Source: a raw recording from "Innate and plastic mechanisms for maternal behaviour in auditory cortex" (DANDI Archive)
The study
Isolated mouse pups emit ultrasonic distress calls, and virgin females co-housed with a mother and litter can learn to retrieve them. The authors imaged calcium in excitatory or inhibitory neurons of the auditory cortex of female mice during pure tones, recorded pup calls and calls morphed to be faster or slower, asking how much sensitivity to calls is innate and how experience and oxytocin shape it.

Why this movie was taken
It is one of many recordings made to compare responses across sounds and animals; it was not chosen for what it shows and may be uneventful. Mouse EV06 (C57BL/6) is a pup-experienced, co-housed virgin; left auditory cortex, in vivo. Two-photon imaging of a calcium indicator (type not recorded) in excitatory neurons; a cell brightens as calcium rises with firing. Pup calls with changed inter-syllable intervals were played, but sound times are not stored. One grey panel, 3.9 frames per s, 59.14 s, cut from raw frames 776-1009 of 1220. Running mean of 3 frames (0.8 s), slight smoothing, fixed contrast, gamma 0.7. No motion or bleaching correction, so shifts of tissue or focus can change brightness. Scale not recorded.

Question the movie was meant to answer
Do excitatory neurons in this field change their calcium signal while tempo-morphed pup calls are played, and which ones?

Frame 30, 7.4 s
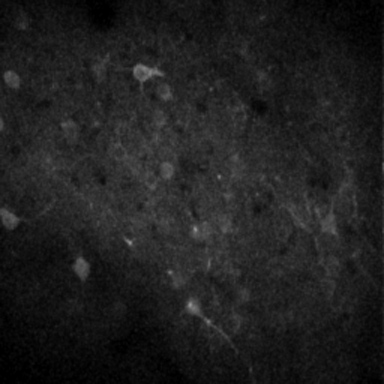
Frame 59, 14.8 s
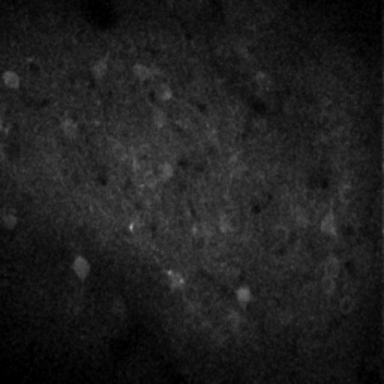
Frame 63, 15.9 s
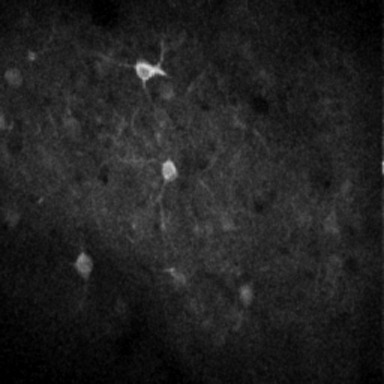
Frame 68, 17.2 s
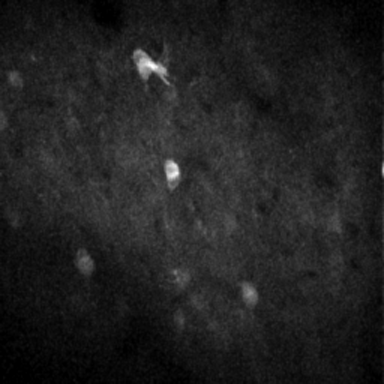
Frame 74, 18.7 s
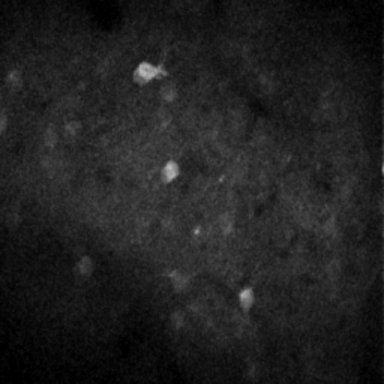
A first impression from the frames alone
Activity onsets cluster roughly every 4 s, possibly a hidden sound-trial cadence. The noted onsets, whichever cells are involved, fall near 6-7, 10-11, 15, 22, 26, 30.5, 34, 38, 42.5, 46, 50.5, 54.5 and 58 s, which is close to one slot every 4 s. Different cells fill different slots: upper, left-edge and lower cells at 7 s; lower right at 10.5 and 26 s; the pair at 15, 38, 42.5 and 54.5 s; isolated plus upper-left at 31 s. The isolated neuron's own rises (about 15, 22, 31, 40, 56 s) sit mostly 7-9 s apart, with one gap about twice that. If real, inference suggests calls presented at a fixed interval, with each cell answering only some presentations, or a slow network or arousal rhythm. That would partly recover the missing sound times. Against it, the slot near 18 s has no clear onset, the 15 s group comes late, and rises near 1.3, 20, 28.7, 39.7 and 51.5 s do not fit. The pattern was found after the fact, from many events and mostly sampled frames.

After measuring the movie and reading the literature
No steady four-second beat in cell activity
Nerve cells in this mouse's hearing cortex light up at scattered times, and when all 72 to 94 detected flares are counted rather than a selected few, no reliable four-second beat is found.

The question is whether neurons in the auditory cortex of a pup-experienced mouse start firing on a hidden beat of about 4 s that could reveal when calls were played. The direct tests, the full 1220-frame recording and the sound log, cannot be run here.

The events are real. Motion-corrected traces gave 94 onsets in 50 regions, or 72 in 40 regions after removing near-duplicates. Most of the reader's times correspond to onsets of particular cells, and different cells fire at different times, but onsets also fill the gaps between the slots.

The beat is not supported. Of 94 onsets, 37 fall in the slots against 35.2 expected. Concentration at 4.0 s is slight. The best period between 3.6 and 4.4 s reaches p=0.032 at one of three thresholds, at 4.20 s, and at none when cluster intervals are permuted. Neuropil shows no 4 s component. An artificial lock of 40% of onsets is recovered in 97% of runs at 0.3 s jitter, but a 20% lock is mostly missed, so weak locking remains possible.

Several results lean the other way. Onsets are modestly grouped at two of three thresholds. A 3.45 s period gives p=0.026 with all regions. The same mouse's other4 movie peaks near 3.8 s (p=0.012-0.076), but not against cluster shuffling (0.32-0.39), and other6 folds at 4 s with p=0.02 among 84 tests. Periods and phases disagree, and none of the five other movies locks at 4.0 s. Restoring five set-aside times lowers the reader's concentration from 0.89 to 0.50, although trimming order-shuffled lists reaches 0.89 only 1.3% of the time.

I first proposed that activity accompanies tissue jolts. Further checks narrowed this. Around the largest jolt, 38.7 s, 7 of 40 distinct regions have onsets; around 15.4 s only 3, and around 28.7 s none, with about 2 expected. Significance depends on the motion threshold, and the order of cell and shift reverses between the two main jolts. Focus also changes: six weakly active somata changed by up to 20%, so faint onsets near jolts are unsafe. The upper and central cells are not explained this way: their dendrites light and fluorescence rises several-fold. Movement-related activity in auditory cortex is known (PMC10499203); here its cause is untested.

The trial interval is unknown. File lengths hint at 10.24 or 5.12 s trials (inference), with mixed, uncorrected support. The source paper could not be opened.

I conclude that this clip shows sparse, irregular activity, some of it possibly sound-driven, and no robust 4 s cadence.

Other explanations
1. Calls every 4 s with each cell answering a few. For: a 20% lock is missed in 65-84% of runs; medium-threshold p=0.032. Against: 37 of 94 onsets in slots versus 35.2, not robust, no shared phase. About 4%.
2. Calls at a longer interval. For: file lengths of 20 frames plus multiples of 400 would suit 10.24 or 5.12 s trials (inference); tone-train movie other5 has a neuropil autocorrelation peak near 10.5 s (read from plot). In a check main onsets at 5.12 s p=0.042, and 10.24 s p=0.010, 0.014, 0.042 in 3 of 6 movies (other4, other5, other2), uncorrected. Against: folded neuropil and rises at 40 frames significant in 0 of 6 movies; at 20 frames 1 of 12 tests (other5 neuropil p=0.030). Some events being sound-driven at unknown times: about 35%.
3. Slow network or arousal rhythm. For: main neuropil at 5.6 s, p=0.005. Against: not 4 s; 0 of 5 other movies have a significant neuropil peak. About 6%.
4. Motion or focus artefact. For: focus does change: six weakly active somata changed by -15% to +1% across the 15 s jolt and -20% to +14% across the 38 s jolt, so faint onsets near jolts may be false. Against, for the upper and central cells: rises of about 2 to 5 dF/F, lit dendrites, activity outlasting the shift. About 5% for these, higher for faint regions.

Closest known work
Nearest opened paper: PMC10499203 (passage only): auditory cortex ensembles in mice jointly encode sound and locomotion speed, and many neurons' spontaneous activity tracks locomotion. Same: auditory cortex activity and movement. Differs: locomotion measured there; here only tissue displacement, with one convincing burst. Nothing is left as new.
PMC8387235 (passages opened): responses to played pup calls in left auditory cortex grow in co-housed virgins (single units, photometry). Same: animal model and area. Differs: no two-photon, no onset cadence in the passages read.
PMC13431271 (passages opened): photometry of auditory cortex during maternal behaviour in freely behaving mothers. No onset cadence in passages read.
PMC13321355 (passages opened): brain-wide pup-call responses after experience; no relevant timing data in passages read.
PMC12828892 and PMC10070758 (abstracts only): pupil-linked arousal and cortical state; infra-slow rhythms and locus coeruleus in awake rats. Neither concerns a 4 s onset cadence in auditory cortex.

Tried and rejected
Duplicate frames: none. Five detection settings: slot counts 35/87, 50/128, 37/94, 18/43, 43/95 against 32.6, 48.0, 35.2, 16.1, 35.6 expected; always slightly above expectation. A check's cluster null permuted intervals but left cluster contents in order; a check shuffles both and agrees. A first neuropil run failed on missing values and was redone. Folding at seven periods in six movies: scattered uncorrected hits, no shared phase. My first title, activity accompanying tissue jolts, is withdrawn: it rested on near-duplicate regions and two jolts.
Processing: the 3-frame running mean blurs onsets by about 0.26 s and cannot create a 4 s period. The 59 s excerpt holds only about 15 cycles, which limits power and favours chance alignment. Sampled still frames and selection of times could produce the reader's grid. Uncorrected motion was registered in-plane only; focus shifts remain.

